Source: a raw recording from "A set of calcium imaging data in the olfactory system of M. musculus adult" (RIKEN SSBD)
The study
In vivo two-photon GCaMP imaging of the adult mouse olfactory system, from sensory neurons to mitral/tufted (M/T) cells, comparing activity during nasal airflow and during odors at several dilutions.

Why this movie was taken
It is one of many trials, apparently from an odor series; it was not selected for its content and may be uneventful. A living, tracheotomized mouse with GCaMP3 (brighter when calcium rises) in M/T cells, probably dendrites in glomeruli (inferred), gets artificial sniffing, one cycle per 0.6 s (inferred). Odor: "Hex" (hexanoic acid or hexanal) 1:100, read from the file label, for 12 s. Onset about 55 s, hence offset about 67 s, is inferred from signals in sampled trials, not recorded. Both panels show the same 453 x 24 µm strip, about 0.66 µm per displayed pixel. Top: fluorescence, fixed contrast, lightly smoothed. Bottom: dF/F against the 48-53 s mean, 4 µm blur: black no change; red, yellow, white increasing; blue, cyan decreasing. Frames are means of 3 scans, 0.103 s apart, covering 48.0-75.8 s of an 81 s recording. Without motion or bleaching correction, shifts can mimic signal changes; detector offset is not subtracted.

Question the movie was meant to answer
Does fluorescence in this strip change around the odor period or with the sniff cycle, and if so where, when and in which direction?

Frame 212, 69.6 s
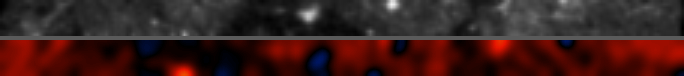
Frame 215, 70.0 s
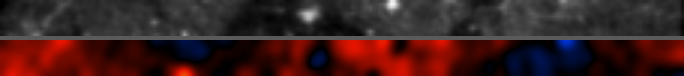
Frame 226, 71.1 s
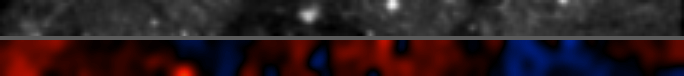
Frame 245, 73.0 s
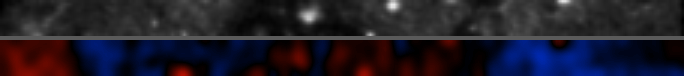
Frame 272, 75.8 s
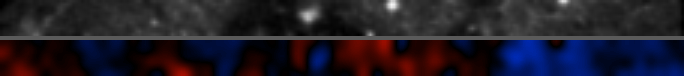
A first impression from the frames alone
Post-odor deficit seems to need both odor drive and prior airflow drive. Odor strength alone does not predict the after-effect. Tufts beside the compact bodies are held near 50% for most of the odor yet end slightly above baseline, and they had almost no airflow rhythm beforehand (1-2%). The core across the gap, driven far less (cycle mean about 18-35%) but with a ±6% airflow rhythm, ends about 6% low. The textured neuropil had both and ends about 12% low. The outer margin had airflow rhythm but little lasting odor drive and shows no deficit. This revises the last note's link to odor strength alone. Inference: adapted sensory neurons stop supplying the airflow-driven calcium contained in the baseline, so regions without that calcium have little to lose.

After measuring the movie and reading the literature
After odor, airflow rhythm weakens where brightness dips
In four repeat recordings of one strip of a mouse's smell-processing brain tissue, areas that ended dimmer than before an odor had also lost some or all of their normal pulsing with each puff of airflow, but some areas that stayed bright lost pulsing too, so the link is suggestive and its cause is untested.

Tests that could decide the cause were not available: no trial without odor, none with airflow stopped, no sensory-neuron imaging and no second field. What follows concerns four repeats of one strip holding perhaps four or five glomeruli.

Mitral and tufted cell dendrites here brighten with each artificial sniff even in clean air. The first reader proposed that a glomerulus falls below baseline after odor only if it was both strongly driven by odor and rhythmic with airflow beforehand.

The observation holds for this trial: textured neuropil is about 14% and 7% low (left and right parts), core 8% low, tufts and margin above baseline. Core deficit and tuft and margin surplus occur in 4 of 4 trials; a clear textured deficit in 2 of 4. A stable control body and small predicted motion effects argue against bleaching or sideways drift; focus shift is not fully excluded. The colour scale understates dim tissue, so the tufts are driven more strongly and have more rhythm than reported.

The two-factor rule is not sufficient. Margin and core have nearly equal gray products but opposite ends in 4 of 4 trials, and textured A has an equal or larger product in the two trials where it is hardly low. Lingering odor could hide the deficit there.

A better, exploratory correlate is loss of rhythm: r=-0.71 to -0.79 over 28 region-trials whichever intensity scale is used. Several results weaken it. Measuring loss with its phase gives only -0.53. One trial gives -0.36. Tufts lost rhythm in 4 of 8 cases without falling below baseline. Core loss and core level do not clearly vary together across trials.

The firmest new observation is the textured region's rhythm after odor. It is turned by 163-180 degrees from the earlier airflow rhythm in 4 of 4 trials and 59 of 60 columns, in both panels, so neither averaging nor scaling made it. It continues a shift that began during odor and fades as brightness sinks. The simplest reading is lingering odor response with the airflow response missing; inhibition locked to airflow is a serious rival. A leaky-indicator estimate is compatible only if the indicator decays slowly, near 0.5 s, which was assumed.

So the idea that baseline contains airflow-driven calcium which can go missing is plausible but not shown. The nearest paper opened reports lowered odor responses after long odor; another shows airflow sustains basal glomerular calcium. Resting level and airflow rhythm compared region by region after odor are what is left, and the likely source paper could not be read.

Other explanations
1. First reader's rule (odor drive x prior airflow rhythm). Against: margin and core have near-equal gray products and opposite ends in 4 of 4 trials; textured A has an equal or larger product in FOV1_7 and 8 (0.198-0.207) than in 9 and 10 (0.166-0.177) yet the smaller deficit, although lingering odor may hide it there; the dim neighbour ends low with little of either. For: r reaches -0.47 in the colour panel or with a larger black level. As a sufficient rule about 0.1; as a necessary condition not excluded.

2. Inhibition within the bulb or mitral/tufted after-hyperpolarisation. Lowers mean and rhythm together; an inverted rhythm is what airflow-locked inhibition would give; the dim neighbour fires an offset burst near 67-68 s. Against: the inverted rhythm continues the odor-period phase and shrinks as the level falls. About 0.4.

3. Lingering odor or unfinished decay. Explains textured in FOV1_7 and 8 and perhaps the tufts. Contributor 0.9; cannot alone go below baseline, under 0.05 as full cause.

4. Motion, focus or bleaching. Lateral shift predicts 0.015 or less in the deficit regions. About 0.05, focus not fully excluded.

5. Projection, averaging or scaling. Each frame is a mean of 3 scans at 0.103 s, about six per 0.6 s sniff, enough for the sniff frequency and too fast to create a shift lasting seconds. ROI averaging of mixed phases is excluded for the inversion (59 of 60 columns). Black level changes sizes but not the sign or the phase. Baseline choice (48-53 s) could matter only if earlier drift was large; pre-odor 2.4 s windows vary by about 0.05 or less in core and 0.024 in textured. About 0.03.

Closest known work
Nearest opened: PMC4585128 (passages read): 30 s odor lowers later glomerular responses to odor for minutes in GCaMP2 mice, attributed to reduced peripheral input. Same: glomerular calcium on the mitral/tufted side after long odor. Differs: tests odor responses, not the resting level or airflow rhythm. Left as new, if the source paper does not have it: resting level and airflow rhythm after odor compared region by region, and the inverted rhythm.

PMC13116878 (passages read): basal glomerular calcium is partly airflow-driven and falls when a nostril is plugged. Differs: awake, no prior odor as cause.

PMC6597857 (passages read): artificial inhalation; clean-air responses rare, phasic suppression visible only with ongoing activity. Differs: 0.25 Hz, no post-odor baseline in passages.

PMC7378796 (passages read): baseline sniff-locking and odor-evoked phase shift in putative mitral cells. Differs: passages do not cover the time after odor.

PMC6768483 (passages read): glomeruli responding after odor removal, some pressure-sensitive. Differs: sensory terminals, increases.

PMC4672005 (passages read): passages did not bear on offset.

PMC3761593 (odor afterimage) and PMC4299258 (receptor-dependent mechanosensitivity) could not be opened; the first may be closer than anything read.

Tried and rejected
Product rule: rejected as sufficient, though r varies from -0.28 to -0.47 with the intensity scale. Three loss measures were tried (amplitude, phase-signed, fractional); the amplitude one was strongest, the other two -0.53 to -0.63 over 28 region-trials. Exponential-plus-constant fits: core constant -0.12 to -0.165; textured constants poorly determined in FOV1_7 and 8, gap fit failed in FOV1_9. Colour panel for strong responses: saturates, replaced by gray. Bleaching and lateral motion rejected. Treating post-odor textured rhythm as surviving airflow rhythm: rejected, phase inverted.

